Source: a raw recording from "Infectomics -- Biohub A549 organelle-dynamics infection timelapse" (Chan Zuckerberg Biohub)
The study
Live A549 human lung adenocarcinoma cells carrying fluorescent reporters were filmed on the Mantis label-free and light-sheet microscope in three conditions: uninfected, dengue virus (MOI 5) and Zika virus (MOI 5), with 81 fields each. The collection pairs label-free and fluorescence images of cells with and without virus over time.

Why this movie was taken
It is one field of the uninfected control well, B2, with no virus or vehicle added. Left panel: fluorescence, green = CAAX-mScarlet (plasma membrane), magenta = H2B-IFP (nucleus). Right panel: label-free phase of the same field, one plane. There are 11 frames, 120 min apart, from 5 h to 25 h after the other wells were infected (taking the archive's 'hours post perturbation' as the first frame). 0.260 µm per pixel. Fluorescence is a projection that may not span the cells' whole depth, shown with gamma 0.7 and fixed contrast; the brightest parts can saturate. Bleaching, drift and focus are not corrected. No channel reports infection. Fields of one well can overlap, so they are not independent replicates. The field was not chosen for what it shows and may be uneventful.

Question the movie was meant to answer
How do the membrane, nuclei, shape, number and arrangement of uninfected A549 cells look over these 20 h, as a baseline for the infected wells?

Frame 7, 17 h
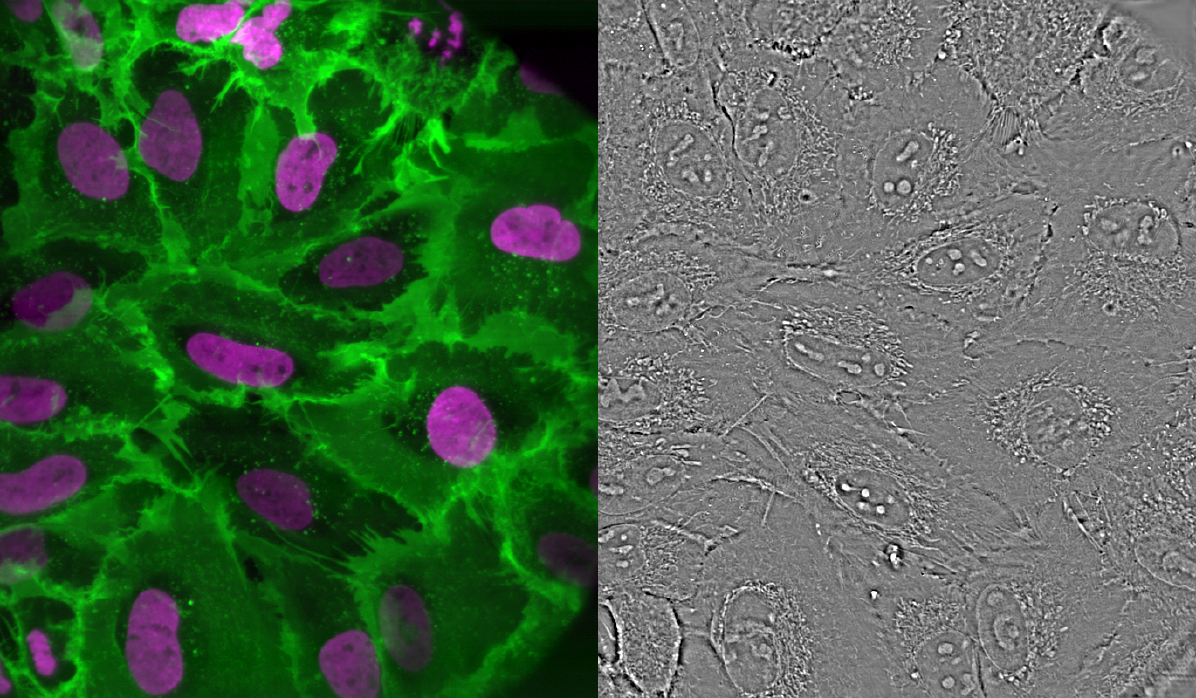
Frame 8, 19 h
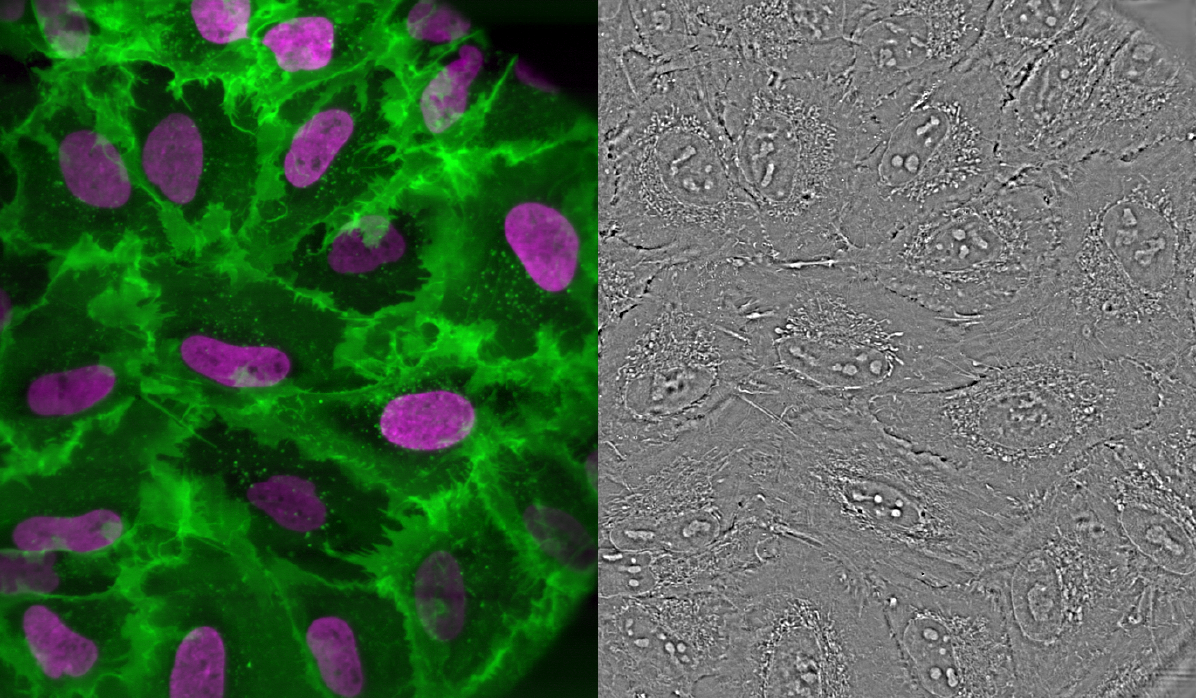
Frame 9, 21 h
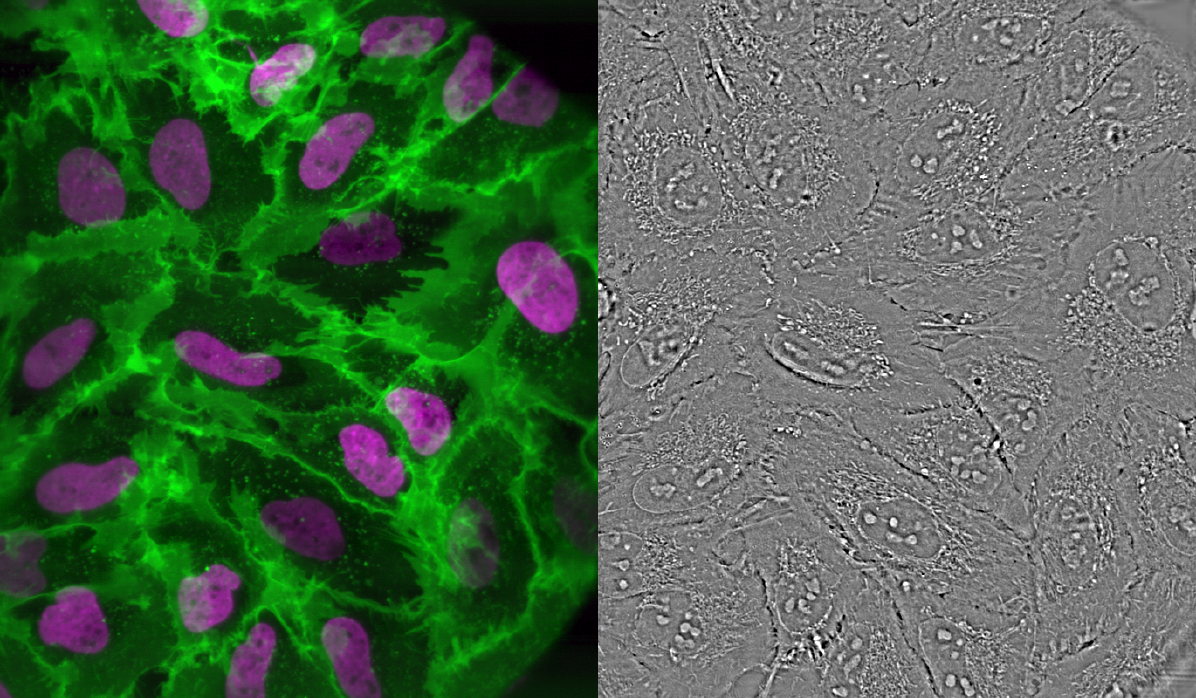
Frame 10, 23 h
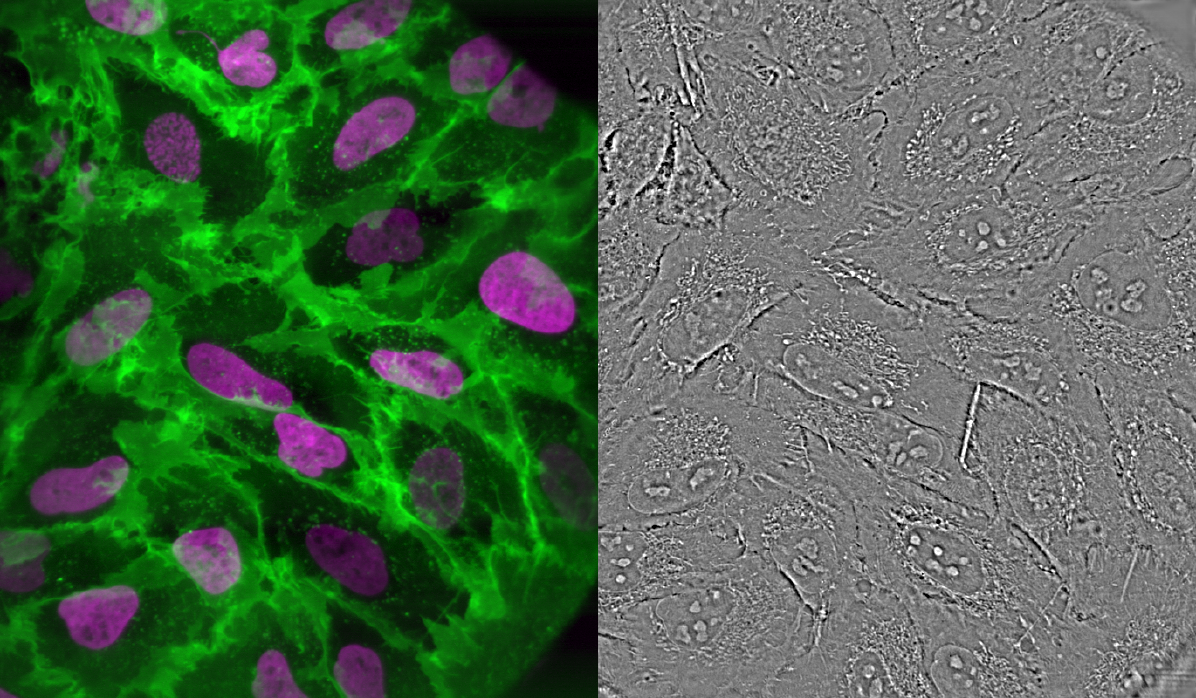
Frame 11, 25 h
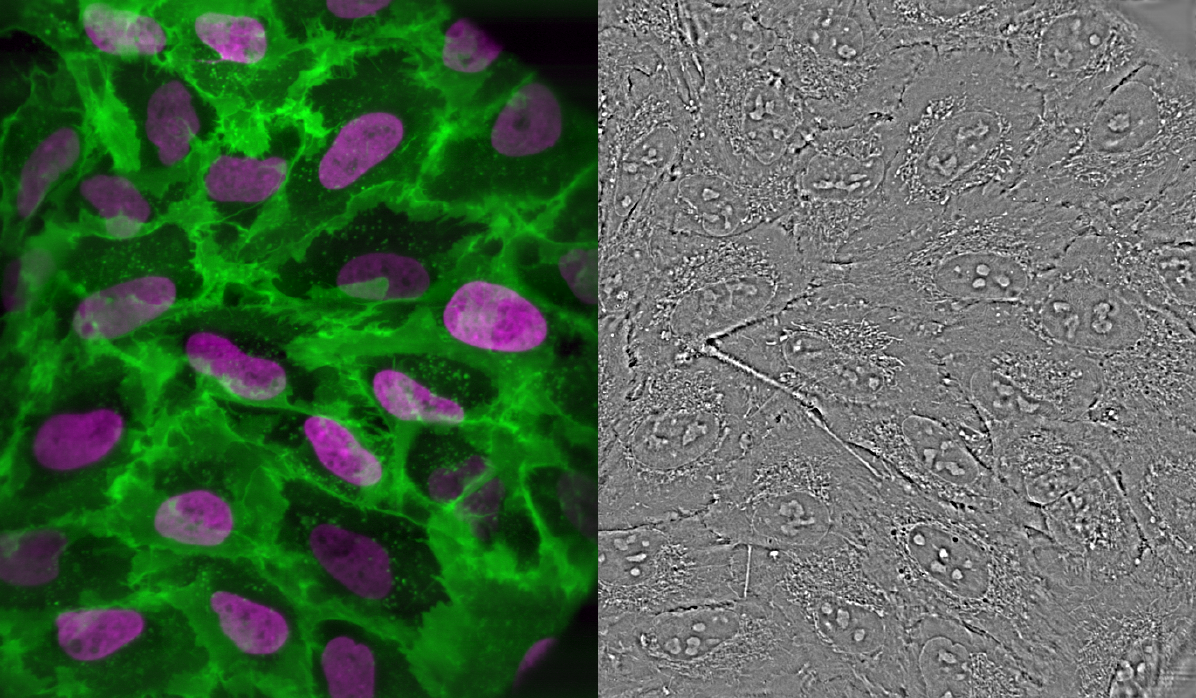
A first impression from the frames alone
An uninfected pair stays tied by an H2B thread after mitosis, and one sister keeps a chromatin tail for at least six hours. Two adjoining lobed nuclei at 17 h, one drawn to a point, are joined by a fine H2B thread at 19 h. As they separate, one nucleus trails a long taper (21 h), a curved tail ending in a knob facing a stub on its sister (23 h), and a straight tail (25 h). A chromatin bridge stretched by crawling sisters is the likeliest reading. Bridges are known in cancer lines. What deserves attention is that the tail is not reabsorbed although the cell respreads normally and its nucleus rounds out. The break itself is inferred, because loss of histone from the stretched middle would look the same.

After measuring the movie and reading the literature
Chromatin bridge lingers between two newborn cancer cells
In an untreated dish of lung cancer cells, one pair of nuclei that had probably just divided was joined by a thin strand of chromatin, and for the next hours one of them still carried a long chromatin tail pointing at its partner.

This rests on one pair of nuclei: 1 of 13 divisions picked out by eye in four uninfected fields. Tests that would settle it, z-stacks, a BAF or DNA marker and frames minutes apart, cannot be run on these data.

The first reader's thread is there. Two very bright, lobed nuclei appear together at the top edge at 17 h, where one bright mottled nucleus lay at 15 h. At 19 h a narrow H2B ridge crosses the gap at a membrane-rich junction. Afterwards one nucleus carries a tail of 9.9, 11.4 and 8.8 µm at 21, 23 and 25 h, several times background over most of its length and not membrane bleed-through.

Several measurements cut against the full claim. The joining level at 19 h is not unique: among 46 nucleus pairs at similar gaps it ranks second, so the case depends on the narrow ridge. From 21 h the two main nuclei are no longer joined in H2B above the ordinary level for such gaps. The tail's share of nuclear H2B falls from about 2.0% to 1.2%, although some may be hidden against the nucleus. The nucleus rounds only slightly. The opposing stub is near the crosstalk range, and the nuclei, matched in brightness at 19 h, differ at 25 h. The tail is seen for four hours; six holds only for thread plus tail.

The best reading is a chromatin bridge from a division between 15 and 17 h. That division is inferred. The origin of the bridge and stretching by crawling are untested, and whether the DNA broke is undecided. Projection could overlay signal from another depth or hide a faint link, and gamma and reduction affect the intensity shares; a stray overlay is unlikely because the tail stays on the same nucleus in three frames. Two-hour sampling hides the anaphase and any break.

Elsewhere, three uninfected fields show no comparable tail. A Zika field has one thread with a knob in an apparently failed division; a dengue field has a transient protrusion that is not a bridge. No rate or virus effect follows.

No paper comes with the record. The nearest work opened, PMC7347108, shows induced bridges lasting about 10 h, with stubs reaching the next mitosis; HeLa H2B-GFP films show bridge remnants as buds. What is left is one untreated A549 example: useful as a caution when scoring nuclear defects in infected wells, not a new phenomenon.

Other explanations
(1) Nuclear herniation or rupture without division, about 5%. A dengue-field nucleus has a diffuse H2B protrusion at 15 h that is gone at 17 h, so such events occur in this line; the focal thread is narrow and lies between two nuclei. (2) Unrelated cells in contact, about 3%. Unique matched brightness at 19 h argues against it; divergence by 25 h argues for it. (3) Third-cell or out-of-plane signal overlapped by projection, about 2%. The tail is attached to the same nucleus at 21, 23 and 25 h while that nucleus turns; no z-stacks. (4) Blur or membrane crosstalk: excluded for the tail and unlikely for the 19 h thread (narrow ridge); possible for the opposing stub.

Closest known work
Nearest: PMC7347108 (opened, passages). Induced chromosome bridges persist into interphase with median lifetime about 10 h; histone reporters are compromised by stretching while GFP-BAF is not; taut and slack segments; broken stubs reach the next mitosis. Same: thread, curved tail, time scale. Differs: induced, RPE-1 among others, BAF reporter, bridges averaging about 140-160 µm in the conditions quoted. PMC2851613 (opened, passages): HeLa H2B-GFP; part of a bridge may remain as a nuclear bud (29% of buds seen just after mitosis); hydroxyurea, buds not a long tail. PMC12528419 (opened, passages): bridges deform daughter nuclei, less so after breakage; the canal can stay intact after the DNA breaks. PMC8505897 (opened, passages): bridges break in mitosis or persist; retraction of a broken fibre. PMC3206950 (abstract only): interphase budding with a thin chromatin stalk. Left as new: only an untreated A549 H2B-IFP example.

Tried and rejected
Thin-H2B detector on all 66 frames: finds the tail at 21, 23 and 25 h but misses the short 19 h thread, so its zeros elsewhere exclude long tails only. Other hits inspected: field-edge nuclei, perinuclear puncta and dim outlines, except the Zika thread at 7 h, which runs from a nucleated cell into a neighbouring cell part with no main nucleus; at 9 h a small H2B body lies beside a lobed nucleus, suggesting a failed division; one case, not attributable to the virus. Joining level for 524 nucleus pairs: does not by itself separate the focal link from close pairs. Twelve other divisions at low threshold in uninfected fields: no strand, though one pair has small H2B bodies beside its facing edges. A pair of nuclei meeting at a point in mid-field at 23 h shows no thread.

